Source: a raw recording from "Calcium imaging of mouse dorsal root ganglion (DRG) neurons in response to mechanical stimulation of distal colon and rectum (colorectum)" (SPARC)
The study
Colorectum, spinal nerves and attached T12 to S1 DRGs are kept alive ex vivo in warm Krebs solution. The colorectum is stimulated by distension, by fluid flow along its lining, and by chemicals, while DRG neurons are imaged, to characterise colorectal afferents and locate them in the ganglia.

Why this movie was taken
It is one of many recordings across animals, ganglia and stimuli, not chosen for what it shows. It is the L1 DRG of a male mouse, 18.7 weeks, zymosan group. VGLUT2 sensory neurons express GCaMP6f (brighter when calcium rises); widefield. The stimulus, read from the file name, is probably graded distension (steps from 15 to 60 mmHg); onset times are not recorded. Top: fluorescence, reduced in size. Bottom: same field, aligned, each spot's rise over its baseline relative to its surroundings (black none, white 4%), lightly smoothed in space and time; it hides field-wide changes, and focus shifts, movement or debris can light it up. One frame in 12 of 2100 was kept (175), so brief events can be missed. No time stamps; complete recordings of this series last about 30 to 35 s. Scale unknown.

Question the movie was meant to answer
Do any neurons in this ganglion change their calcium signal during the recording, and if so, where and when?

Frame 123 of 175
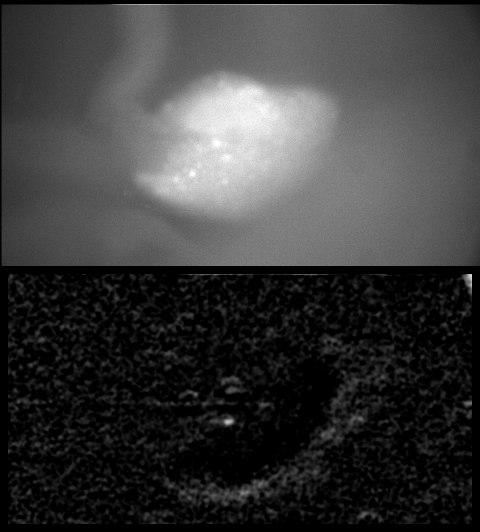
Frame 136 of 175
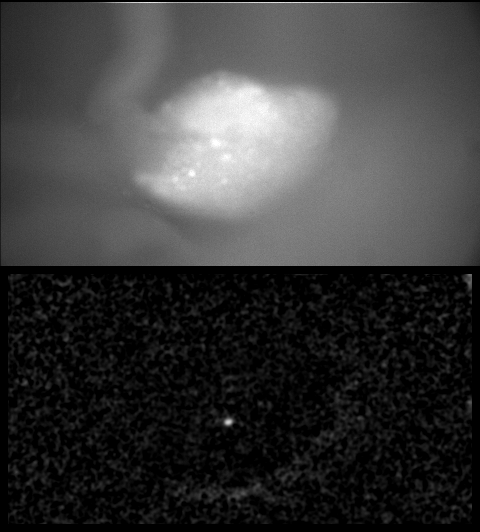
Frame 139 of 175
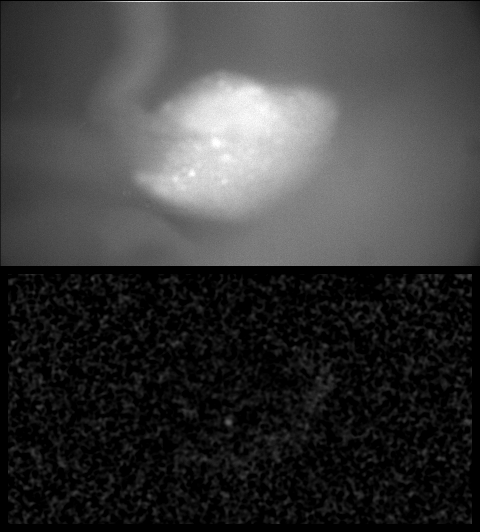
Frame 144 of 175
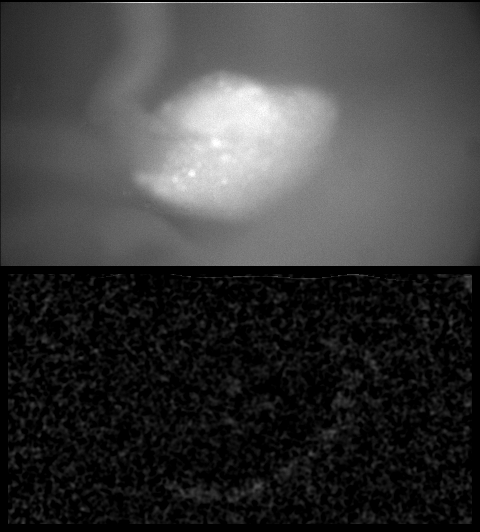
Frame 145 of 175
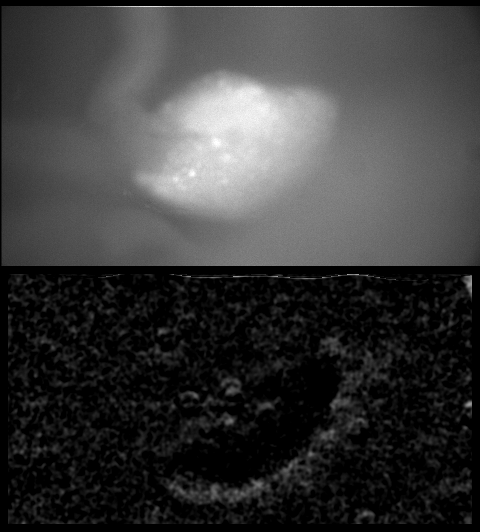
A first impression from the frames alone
One neuron holds a calcium plateau through the second half of the third displacement and outlasts its reversal. Seen: a compact, filled, soma-sized spot is faint at frame 120, strong at 123 to 135, still strong at 136 when the rim and dust arcs have nearly vanished, weak at 139 to 140 and lost in the flicker by 144. Its survival as the tissue moves back, followed by a smooth fall, is the best evidence in the movie against movement. Known: spikes invading a DRG soma admit calcium, and GCaMP6f recovers over roughly 1 to 2 s. Inferred: a train of spikes that stops near the end of a distension step, so this may be a distension-sensitive colorectal afferent. Pressure was not recorded, and one coincidence does not exclude spontaneous firing.

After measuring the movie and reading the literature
Neuron brightens at some tissue shifts, not others
One nerve cell really brightens during the third tissue shift of this recording, but across two recordings it brightened in only three of eight such shifts, and in different ones each time, so the single event does not show that the cell reports gut stretch.

First, what could not be tested. Deciding whether this neuron serves the colon, or responds to stretch, needs logged pressure, nerve stimulation or block, and more repeats. None is available. The one reproducibility test that could be run went against the first reader's interpretation.

The event itself is real. A soma near the middle of the L1 ganglion brightens by 4-5% from frame 121, holds to 135 and is back by 142-144. None of seven neighbours shows it and none of 155 control positions reaches its peak. It appears in the raw panel and survives changes of baseline and spot size. Its decay, roughly 0.8 s after the tissue moves back, matches the 1-2 s recovery of this indicator, so 'outlasting' needs no afterdischarge.

The movie holds four growing displacements, like the paper's four pressure steps; the pressures are inferred. The same soma rises again at the start of the fourth and fades while it is held. That was missed, and it supports a mechanical link. In the repeat recording of the same ganglion, however, the location is active around the first, smallest displacement and silent in the third and fourth. An artificial 4.5% spot placed there was recovered, so the silence is genuine. In all, 3 of 8 displacements are accompanied by activity, and no displacement size clearly in both runs. In one flow recording the cell is active late, including frames 169-175; in the other it is not.

Is it then spontaneous? That is not shown. Four of five bursts in the distension movies begin inside a displacement, active frames favour steps (pooled p=0.045; 0.08 and 0.34 per run), and the cell is never active in 131 frames before the first displacement. That silence could be chance (probability 0.15). Against a link, onsets and offsets do not sit closer to edges than shifted controls, and one burst starts in a gap. An unreliable mechanosensitive cell and a cell firing intermittently by itself are about equally likely; a reliable high-threshold afferent is unlikely. Identity between focal layers is likely, not proven; if wrong, the repeat loses its force.

The source paper sorts cells by evoked responses and, in the text read, describes no such behaviour. Intermittent calcium activity in ganglion neurons, commoner with inflammation, is already published. One location in one zymosan mouse says nothing about zymosan or about colorectal afferents in general. What remains is a caution: one coincidence with a step was not enough to classify this cell.

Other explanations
1) Unreliable or history-dependent mechanosensitive neuron (desensitising, or driven by contraction or movement rather than pressure), about 40%: fits the 4 of 5 burst starts inside steps and the silent baselines; does not by itself explain the 60-64 burst starting in a gap or 169-175 in the flow run, though flow may still have been on. 2) Intermittent firing independent of the stimulus, about 45%: fits the mismatch between runs and the non-significant edge tests; the silent baselines and step excess lean against it. 3) Reliable high-threshold distension afferent, about 8%: steps 3 and 4 of the main movie fit; steps 3 and 4 of the repeat do not. 4) Movement, focus or dust, about 2% for the main event: neighbours flat, the larger step 4 gives a smaller fading signal. For the 120-134 burst in Lyr1_3s_S motion is a larger worry, and 5 of 154 controls there have as many active frames. 5) The remainder, about 5%: two different cells in the two layers. Patches correlate 0.89-0.90 after shifts of about 2-3 px and centroids agree within 3 px, but the focal plane differs. If so, the repeat says nothing and rival 3 gains.

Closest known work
Nearest opened: PMC11017743, in vivo GCaMP6s in L4 DRG; spontaneous transients in 31.5% of neurons in CFA mice versus 10.2% in controls, 91.9% blocked by nerve lidocaine. Same: intermittent DRG soma calcium activity. Differs: in vivo, limb inflammation, many cells, block test done; here one cell, no block. PMC7991386 (opened): same preparation and steps; evoked classes only. PMC6513768 (opened by keyword): same lab, 791 lumbosacral afferents; recovery within 1-2 s, matching the decay here; no spontaneous class in passages returned. PMC5468463 (abstract only): stimulus-unrelated nociceptor firing. Left as new: only that one L1 cell in this dataset is active at different steps in two runs; I found that in no paper opened.

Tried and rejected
Simple soma/ring ratio gave a smaller rise, 1.4%, probably because tracking and ring measures were contaminated; replaced by regression. Lyr1 and Lyr2 as one simultaneous two-plane recording: rejected for these files, as step timing is offset by 15-17 frames and dust arcs coincide (inference). Edge locking: not significant. Shared drive with the second active cell in Lyr1_2d at (115,206): correlation 0.09, below the 95% shift limit of 0.57, although both are active around step 1. Lyr2_3s_S: 2 frames over threshold during the largest motion, 6 of 156 controls as high, not counted. L2 movie: several spots follow every step, but some may be motion or debris, so not used as a proven positive control (first parse failed). Could data handling make the event? Not projection: it is in single raw-panel frames. The lower panel's time smoothing does stretch onset and decay, so timing uses the upper panel. The deposited stabilisation and downsizing could distort amplitude, and one frame in 12 could hide brief gaps; neither would give one soma a rise that neighbours lack. The four-step count and z threshold use 3-frame averages. Cannot be run: full-rate trace, logged pressure, nerve block, nerve stimulation.

